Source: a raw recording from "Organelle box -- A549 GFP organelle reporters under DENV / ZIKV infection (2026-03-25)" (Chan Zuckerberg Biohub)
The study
Live A549 human lung adenocarcinoma cells, each well carrying one GFP-tagged organelle marker (NPM1, H2BC21, ACTB, SLC3A2 or G3BP1), were imaged every 6 h under four conditions: two uninfected replicate wells, Dengue virus and Zika virus. No dose is given; filming began a few hours after virus was added to the infected wells.

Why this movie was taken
It is one of 17 uninfected control fields with the SLC3A2 marker, here from well B4, for comparison with the 9 Dengue and 9 Zika fields. Left: GFP-tagged SLC3A2, a plasma membrane marker, as a spinning-disk confocal maximum projection that may not span the whole cell depth (gamma 0.7, fixed contrast; the brightest parts can saturate). Right: label-free phase reconstructed from brightfield, one plane. Scale 0.353 µm per pixel. Four frames only, at 0, 6, 12 and 18 h after the first. Cells may move, divide or detach unseen between frames. Bleaching, drift and focus are uncorrected. Fields of one well may overlap and are not independent replicates. The field was not chosen for what it shows and may be uneventful.

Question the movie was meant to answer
Without virus, what do the SLC3A2 signal, cell shape and cell coverage look like over 18 h, and do they change?

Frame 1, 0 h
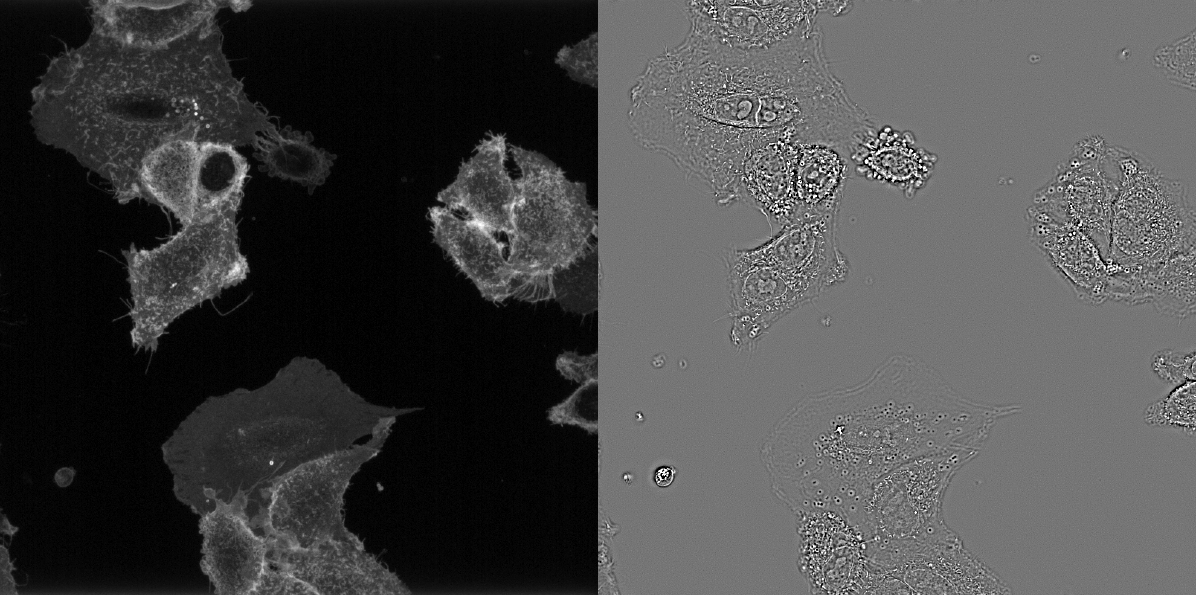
SLC3A2 (CD98 heavy chain) is a single-pass glycoprotein that carries amino acid transporters such as LAT1 and xCT to the cell surface and, in other work, also supports β1-integrin signalling. Its GFP tag therefore outlines the plasma membrane of these A549 epithelial cancer cells. Because the image is a projection, folded or stacked membrane looks brighter, so intensity mixes protein amount with surface shape. This uninfected well sets the baseline for shape, spreading and marker level that any viral effect must exceed.

At the start the cells are sparse, attached in small islands with much bare substrate, leaving room to spread and divide. The compact island carries dense short protrusions, probably microvilli, and its neighbours meet at bright, doubled membranes with gaps still open between them. Fine fibres along its lower margin could be filopodia or retraction fibres. Two broad, thin cells are dimmer, consistent with flatter membrane or lower expression; the upper one appears to hold two nuclei, with bright puncta beside them that may be endosomes. Beside it, a small, dim cell is covered in blebs, meaning membrane is bulging off its cortex. Without virus, that could be early death, division-related blebbing or poor attachment; later frames may help decide.

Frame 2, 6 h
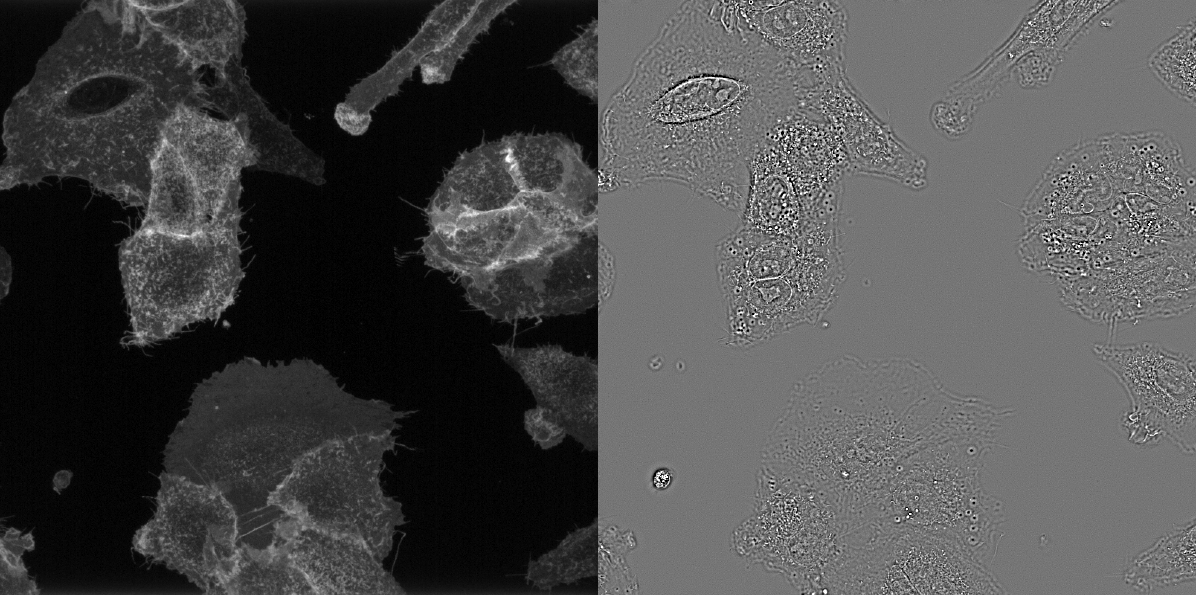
The uninfected cells are spreading and sealing their contacts. In the compact island the gaps have closed, and SLC3A2 now marks seams that stand out nearly three-fold above the cell faces, against about two-fold at the start. The seams are only slightly brighter while the faces have dimmed, so two membranes pressed together or overlapping explain this better than more protein. The two rounded cells under the broad upper cell have flattened, showing microvilli-like texture and a sharp border with the cell below. Such a rounded pair could be recent daughters, but no division was seen. The cell below holds two nuclei within one SLC3A2 outline, so it is probably binucleate.

A smooth wedge-shaped cell now sits where the blebbing cell was, with nearly the same low SLC3A2 signal, less than half that of the broad cells. If it is the same cell, as this suggests, the blebbing was reversible, making early death less likely.

The broad lower cell keeps a thin lamella that also spans the space between its two neighbours, and fine strands cross over it, probably retraction fibres or membrane tethers between them. At least two elongated cells have entered from above, lying side by side, each with a blunt tip bright with folded membrane, perhaps a ruffle or a retracting tail. Much substrate remains bare.

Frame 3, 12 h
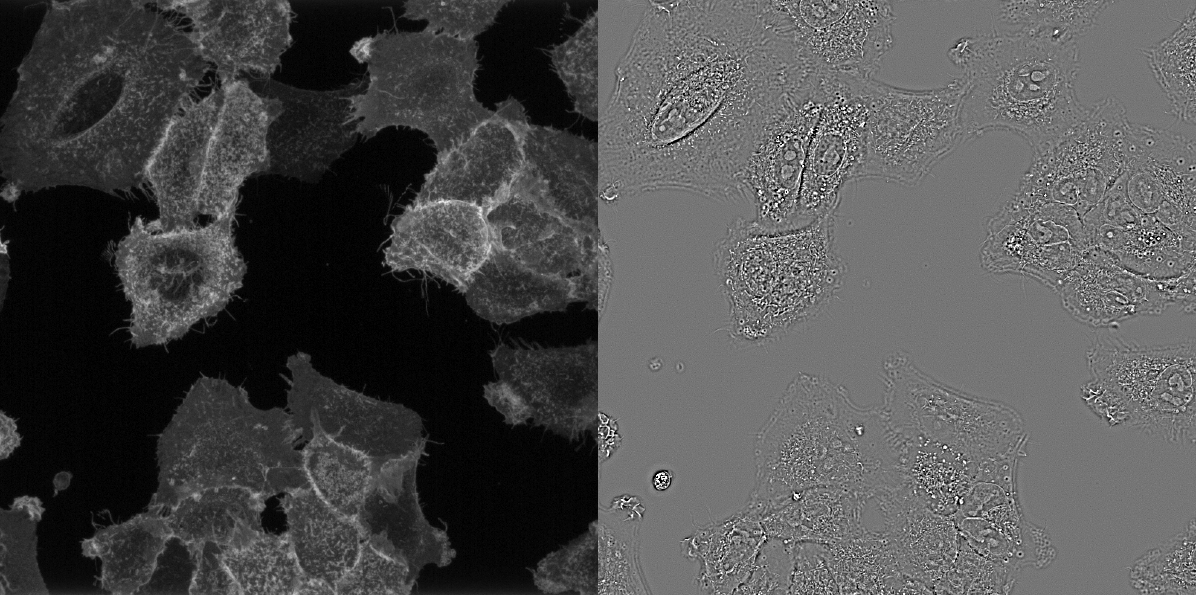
The uninfected cells are joining separate islands into a larger sheet by spreading and migrating, without raising SLC3A2 overall: cells now cover about 56% of the field, up from 45%, while the mean signal over cells is nearly unchanged. A flat, polygonal cell now lies between the compact island and the wedge-shaped cell, which has broadened and meets its finger-like protrusions. It is probably one of the elongated cells after spreading, since one corner still carries a bright ruffled cap, though its path was not seen.

The compact island has spread without coming apart. Its cells still meet or overlap along broad curved borders, but its brightest seam is gone and the seams as a whole are about 13% dimmer. That favours membrane overlap, remodelled as cells shift, over stable accumulation of the marker. One island cell remains compact and bright with microvilli-like protrusions, pushing outward with filopodia or retraction fibres at its free edge.

In the lower group, two similarly dim, flat cells now occupy the area of the broad lamella. They could be its daughters, but rearrangement or arrival of a neighbour is equally possible. A small hole of bare substrate has opened where the thin sheet had joined its neighbours, so contacts here are being undone as well as made. The broad upper cell stays spread, and no widespread rounding or loss appears.

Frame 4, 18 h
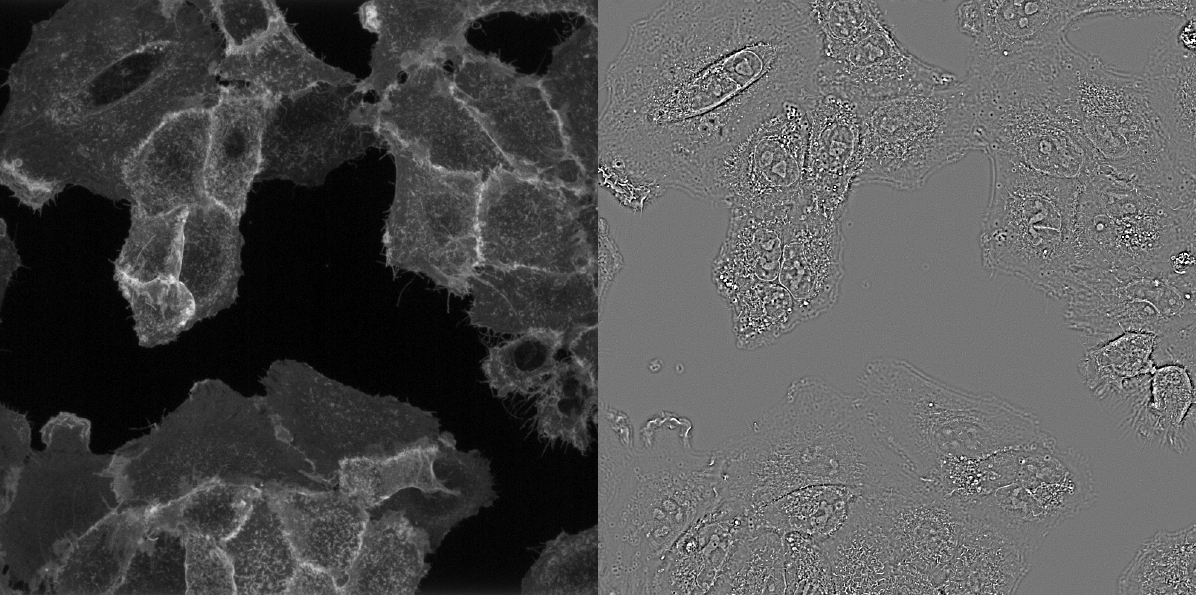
The uninfected cells are settling into a flatter, more continuous sheet, now covering about 68% of the field. The compact island's cells are broad polygons meeting along straight SLC3A2 seams, and they fill ground held at 12 h by the flat newcomer, whose nucleus, recognised by its three nucleoli, has probably moved about 23 µm away. Most island faces changed little since 12 h, but they are about a fifth dimmer than at the start, as expected when membrane spreads out. The seams have straightened without brightening. They probably reflect overlapping or upright lateral membranes, but CD98 is basolateral in intestinal epithelium [PMC2587710], so real enrichment at contacts remains possible.

Cell number is probably rising too. Below the flattened pair, the cell that held two nuclei within one SLC3A2 outline has given way to three membrane-bounded compartments, each nucleated, in much the same footprint. An unseen division into three would fit, as binucleate cells can divide with three poles [PMC3208627], but separation of overlapping cells or a newcomer is not excluded. Below the island, two compact cells with retraction fibres have replaced a flat cell and touch at one narrow, refractile point, like sisters late in division. They are the field's best evidence for a recent division.

The lower group has closed its internal hole and met a neighbour at its side. Over 18 h, coverage rose without widespread rounding or an obvious overall SLC3A2 change, so virus comparisons must allow for spreading and crowding.

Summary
SLC3A2 carries amino acid transporters to the plasma membrane, so its GFP tag traces how these epithelial cancer cells shape their surface and meet their neighbours. At 0 h, the uninfected cells formed sparse islands. Some were broad and dim, others compact with dense microvilli-like protrusions, and one was blebbing. By 6 h, a rounded pair had flattened, a smooth wedge-shaped cell lay where the blebbing cell had been, and the compact island had sealed its gaps with bright seams. By 12 h, spreading and migration had linked the upper islands through a newly arrived flat cell, while the compact island spread and its brightest seam disappeared; a small hole opened in the lower group. By 18 h, the island had become broad polygons with straight seams, and the lower group had closed its hole. No metaphase or furrow was caught, but a compact pair touching at one narrow refractile point at 18 h indicates a recent division; cells also entered from outside. Contact brightness mainly followed changing membrane arrangement, although true SLC3A2 enrichment remains possible.

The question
This movie answers the question partly. Without virus, coverage doubles, from about 33% to 45, 56 and 68% of the field, leaving about a third bare at 18 h. Three other control fields, one from this well and two from the replicate well, rose from 41–60% to 85–90%, so filling in is the normal course. Cells generally become flatter and more polygonal and share longer contacts, best seen by comparing 0, 12 and 18 h, with some compact cells remaining. SLC3A2 stays at the surface in all four frames, and its mean over cell-covered area is steady here (about 5% lower at 18 h) and drifts up by 7–15% in the other three fields. Locally, the compact island's faces dim by about a fifth, mostly by 6 h. Its seams brighten slightly at 6 h, then straighten and end about 12% dimmer than at 0 h. Shape and coverage are clear. These are projection averages, so marker per cell still needs segmentation, and no viral effect can be judged from controls alone.

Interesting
1. The cell below the rounded pair holds two nuclei at 0 and 6 h within one SLC3A2 outline, but three nucleated compartments fill its footprint at 18 h. A binucleate cell may have divided into three, or overlapping cells separated. Confidence is high in the nuclei and compartments, low in the cause; nuclear and membrane labels filmed every 5–10 min would decide.

2. The blebbing cell probably recovered by 6 h and stayed spread through 18 h. This could mean late attachment or a brief rise in cortical contractility, rather than death; freshly plated stem cells also bleb and then attach and spread [PMC6414319]. Confidence is moderate; frequent imaging with a caspase reporter, with and without myosin inhibition, would test it.

3. The wedge-shaped cell shows only about half the SLC3A2 signal of even the broad, flat cells from 6 to 18 h, even as its shape changes, and the blebbing cell was equally dim. It probably holds less tagged SLC3A2, since those flat neighbours are brighter, but thinner or smoother membrane is possible. Confidence in the dimness is high, in its cause low. Full-depth stacks with a general membrane dye and surface CD98 antibody could separate these.

